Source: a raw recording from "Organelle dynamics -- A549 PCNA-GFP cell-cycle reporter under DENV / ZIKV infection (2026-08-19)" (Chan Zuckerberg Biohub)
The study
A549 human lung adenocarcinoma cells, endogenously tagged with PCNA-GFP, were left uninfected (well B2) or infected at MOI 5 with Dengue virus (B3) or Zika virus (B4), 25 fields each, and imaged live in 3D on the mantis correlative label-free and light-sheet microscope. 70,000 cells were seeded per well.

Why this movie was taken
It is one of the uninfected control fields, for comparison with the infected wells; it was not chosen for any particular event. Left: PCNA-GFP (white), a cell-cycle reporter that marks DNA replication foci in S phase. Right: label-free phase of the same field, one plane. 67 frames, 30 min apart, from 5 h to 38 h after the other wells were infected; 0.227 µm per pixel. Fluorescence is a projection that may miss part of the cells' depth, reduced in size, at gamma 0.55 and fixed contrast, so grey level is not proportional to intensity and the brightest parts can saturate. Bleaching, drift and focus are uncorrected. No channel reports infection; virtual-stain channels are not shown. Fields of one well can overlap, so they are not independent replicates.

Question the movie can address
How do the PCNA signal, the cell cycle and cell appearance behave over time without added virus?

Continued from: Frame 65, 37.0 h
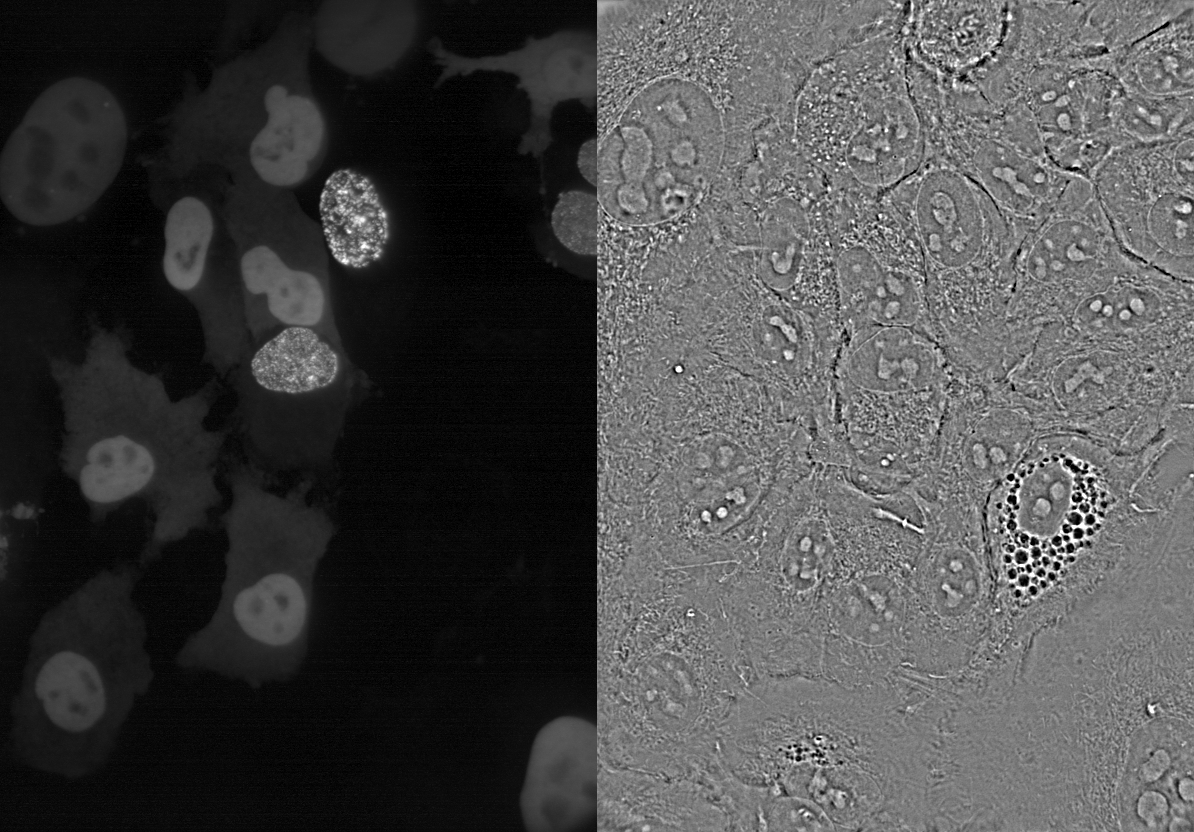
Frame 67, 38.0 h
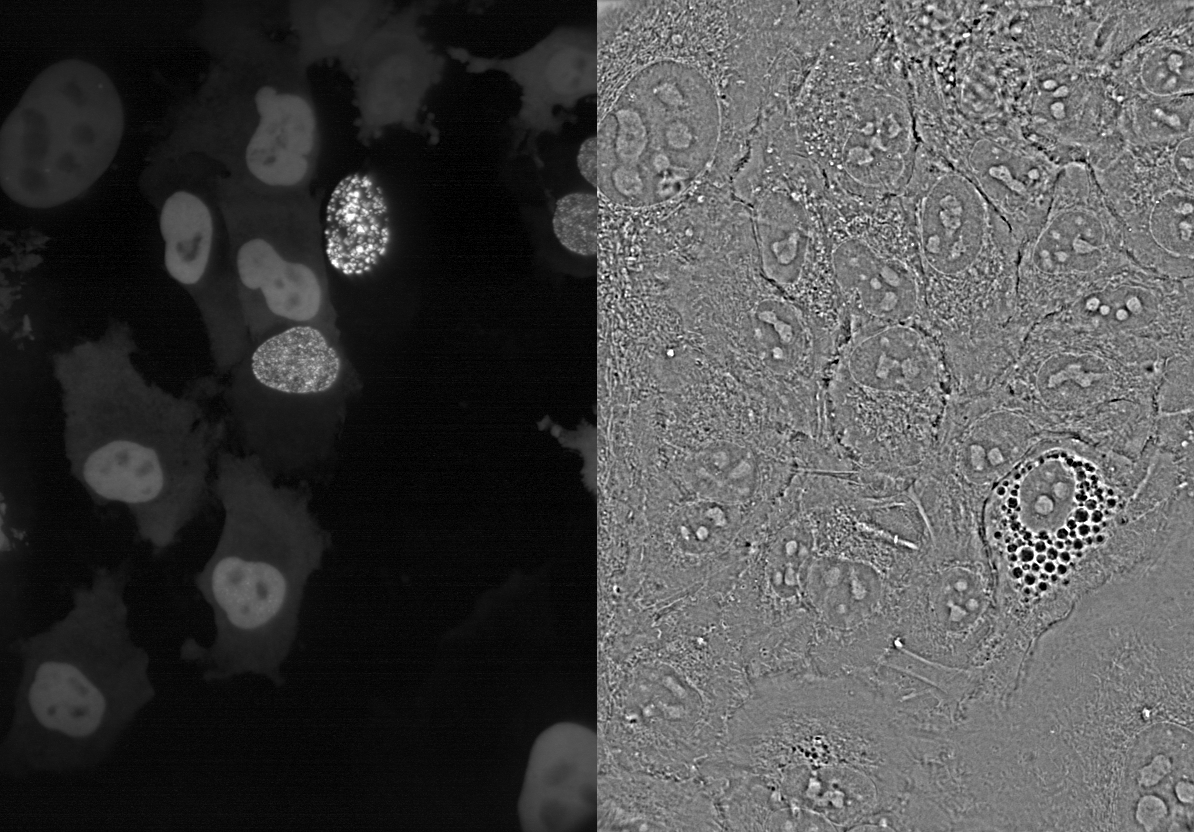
The top-edge cell completes mitosis, confirming that its earlier rounding was division. At 37.0 h it was a ball with dispersed PCNA; by 37.5 h it is blebbing, and by 38.0 h a ragged, respreading daughter has a faint PCNA-positive nucleus, with a second mass at the field edge that is probably its sister. PCNA still in the cytoplasm suggests that nuclear import has only begun.

The upper-edge cell, about 13.5 h into S, gathers its foci into larger, brighter, better separated clusters, probably nearing late S as forks concentrate in heterochromatin. The central cell's lower daughter keeps fine foci at 10 h, so it is still earlier in S; its sister remains smooth at about 16 h. The young daughters form no clear foci.

Two cells are held after S phase without dividing, the budded one smooth for about 14.5 h and the large lower-right one for about 17.5 h, which supports G2 delay or arrest. The large nucleus at the opposite side, diffuse for 33 h, is arrested or very slow in G1 or G2. Without added virus, this field therefore combines repeated divisions with widely varying G1, S and G2, and no clear cell death.

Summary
These A549 cells show their cell-cycle state through PCNA, which gathers on replicating DNA in S phase, is diffuse in the nucleus in G1 and G2, and spreads through the cell when the nuclear envelope breaks down. The asynchronous population kept cycling from 5 to 38 h, with about fifteen divisions, roughly half in cells without visible PCNA-GFP. The central cell was already replicating at 5.0 h, had large late foci at 16.0 h and few left at 16.5 h, stayed in G2 until 20.5 h and split by 22.0 h. Its lower daughter began replicating at 28.0 h.

Timing varied widely. G1 lasted 6–7 h in two daughters but about 17 h in the upper-edge cell. S phase, where both ends were seen, lasted about 16 h in the uppermost and small lower cells; it was at least 11 h in the central cell and at least 18 h in the budded one. G2 ran from 2–2.5 to about 5 h in cells that divided, while two others stayed smooth for over 14 h. Late foci usually cleared within 0.5–1 h, probably as heterochromatin forks terminated together. Dividing cells contracted, many rounding and blebbing, then respread, and tagged daughters reimported PCNA.

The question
Partly. For tagged cells in this field the behaviour is clear. PCNA alternates between smooth and focal (5.0, 13.0 h), coarsens late in S (16.0, 22.0 h), clears in G2 and disperses at mitosis (21.0–22.0 h). Cells stay attached, motile and nucleolated, and the field is more crowded at 38.0 h. I saw no clear death, although one rounding cell at the edge (15.0–16.0 h) was unresolved. Blebbing at mitotic exit and vesicle accumulation occur without added virus, so neither alone would indicate infection. The movie cannot give population rates: few nuclei are tagged, cells leave, G1 and G2 look alike without history, and one field is neither a replicate set nor a comparison with infected wells. Nor can it say whether the imaging light itself lengthens S or G2.

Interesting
1. The central cell's daughters diverge: the lower replicates about 6 h after division, while the upper remains smooth at 16 h. The upper carried a possible micronucleus until 27.5 h, and its nucleus later became two-lobed. In unperturbed non-transformed cells, one sister arrested while the other cycled in about 14% of pairs, linked to replication damage and p53-dependent p21 (PMC5364389). A549 has wild-type p53 (PMC6835885), so inherited damage or missegregation may act the same way. The difference is clear, the cause a guess. Test with p21 and 53BP1 reporters, labelled histone and p53 knockdown.

2. The budded nucleus replicates for at least 18 h, then stays smooth for about 14.5 h; the large lower-right nucleus stays smooth for about 17.5 h after S. Replication stress with G2 arrest is possible. The large nucleus on the other side, diffuse for 33 h apart from a few fixed pinpoint spots and about twice the area of typical neighbours, may be polyploid or senescent. The delays are well supported, the states uncertain. Measure DNA content, EdU, cyclin B1, γH2AX and senescence markers.

3. One untagged crowded cell fills with vesicles from about 23 h, reaching roughly 1–2 µm across by 38.0 h. It is not the droplet-bearing cell of 5.0 h. They look dark while nucleoli look bright, which hints at low-index vacuoles rather than lipid, but focus can invert this contrast. Confidence is low. Test with BODIPY, LAMP1 and dextran uptake.

